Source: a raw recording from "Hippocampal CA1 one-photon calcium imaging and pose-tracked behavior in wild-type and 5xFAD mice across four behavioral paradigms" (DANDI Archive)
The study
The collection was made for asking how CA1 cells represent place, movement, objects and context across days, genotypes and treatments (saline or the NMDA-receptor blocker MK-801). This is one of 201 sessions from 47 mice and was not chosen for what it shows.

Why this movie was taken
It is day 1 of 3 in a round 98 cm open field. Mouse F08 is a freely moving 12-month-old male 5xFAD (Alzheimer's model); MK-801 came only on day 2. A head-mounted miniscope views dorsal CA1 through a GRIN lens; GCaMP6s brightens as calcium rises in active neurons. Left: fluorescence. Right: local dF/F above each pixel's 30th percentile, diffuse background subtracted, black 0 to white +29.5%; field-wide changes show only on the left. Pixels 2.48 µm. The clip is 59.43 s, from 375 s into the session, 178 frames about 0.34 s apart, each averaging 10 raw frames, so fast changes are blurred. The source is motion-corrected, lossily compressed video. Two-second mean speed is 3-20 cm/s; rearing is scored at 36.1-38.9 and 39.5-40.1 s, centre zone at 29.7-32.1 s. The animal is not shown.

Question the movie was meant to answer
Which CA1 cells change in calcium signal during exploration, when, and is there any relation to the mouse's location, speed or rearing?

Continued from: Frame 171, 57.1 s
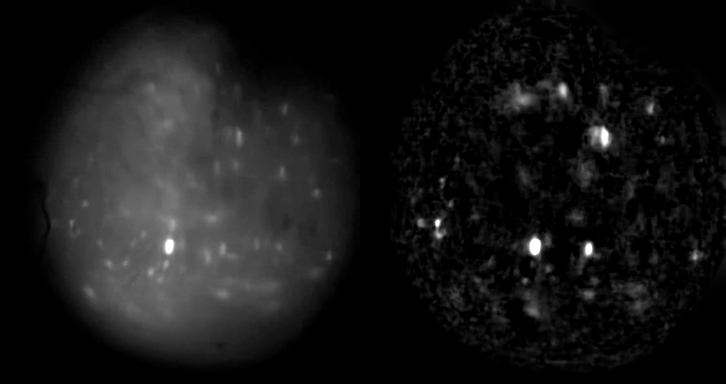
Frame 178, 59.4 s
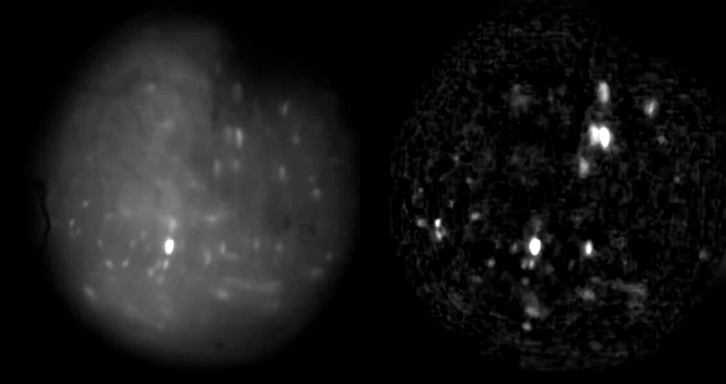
The darker-sector pair fires again, so the slight dimming at 57.1 s was only a lull. The strong cell stays near the display limit, while its weaker neighbour sharpens by 57.8 s and is nearly as bright from 58.4 s. The two are now distinct in raw fluorescence, favouring a second active cell over scattered light. An elongated cell farther out joins by 58.4 s and persists, while a diffuse patch on the other side tightens into a compact source, one that was also active beside the strong cell at 13-18 s. This cluster probably reflects overlapping bursts, though a focus shift could help explain the sharpening.

The compact source and diffuse patch near the border outlast one frame but fade by 59.1 s. The band source weakens slowly, as expected for clearance, while the brightest raw cell stays at the limit and two small neighbours emerge by 58.4 s.

The clip ends with separately timed cells still turning over as the mouse moves along the wall, without scored rearing or centre visits, so this activity needs neither. Place tuning cannot be judged without position; rears and centre visits are too few.

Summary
CA1 neurons, probably mostly pyramidal cells, fire bursts that let calcium in; GCaMP6s reports the rise, then dims as calcium is cleared and unbinds. Throughout the minute a small, changing subset of visible cells was active, and several cells returned repeatedly. The elongated cell at the band's end, beside the darker sector, fired at the start and again at 4.4, 9.7 and 16.8 s, then fell silent for the last half. Its round neighbour fired at 0, 12-17, 35 and 39.6 s, and the small cell below that fired on its own schedule.

The brightest raw cell, near baseline at first, had long events from about 18.5 and 29.9 s, then rose again during the first rear and stayed elevated to the end, with a lull near 51 s. Elsewhere, a large source stayed bright from 28.2 s to nearly 33 s, and two adjacent darker-sector sources were strong by 59.4 s. Neighbours often changed in opposite directions, so separate firing explains most turnover better than shared focus changes, which may still explain some joint onsets and soft patches. In freely moving mice, neighbouring CA1 place cells likewise need not share fields (PMC12933062).

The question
Partly. The movie shows which sources change and when. These are visually judged sources, not verified single cells.

Summed cell activity did not follow 2-s speed (rank correlation about -0.1, no better than time-shifted data). The diffuse raw fluorescence did: it rose with speed (about 0.56), most in the hazier tissue. The same held in this mouse on day 3 and in a wild-type mouse. Out-of-focus activity, brain movement or blood flow could cause it.

Place tuning cannot be tested without position. The brightest cell rose during the centre visit and first rear, but was also strong without either. The round soma rose at the second rear, but had fired at 0, 12-17 and 35 s without one. One centre visit and two brief rears are too few.

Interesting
1. The brightest raw cell combines high baseline with events lasting many seconds, and is again the brightest on day 3. It could be hyperactive, strongly expressing, a place cell, or an interneuron, since the CAG promoter is not pyramidal-specific. CA1 hyperactivity is reported in young 5xFAD slices (PMC8204558), but an in vivo study found no excess baseline bursting (PMC12405281), and a bright cell in a wild-type movie here was elevated for about 20 s. So this cell is not evidence of disease.

2. The elongated darker-sector cell active at 11-20 s, 23.2 s and 55.4-59.4 s had a weaker source about 85 µm away active in the first and last of these, and their signals correlate on day 1 (0.70) and day 3 (0.79). It could be a shared place or a recurring assembly. I am fairly sure of the recurrence, unsure of the link: the pair was picked by eye, the partner was weak on day 3, and about one pair in eight passes such a test. Position and the whole session would decide.

3. A curved streak in the hazier tissue around 37.3 s vanished before the rear ended. It could be dendritic or neuropil calcium, or a vessel shifting or changing calibre. Confidence is low; unaveraged frames, motion traces and a calcium-independent channel could separate these.

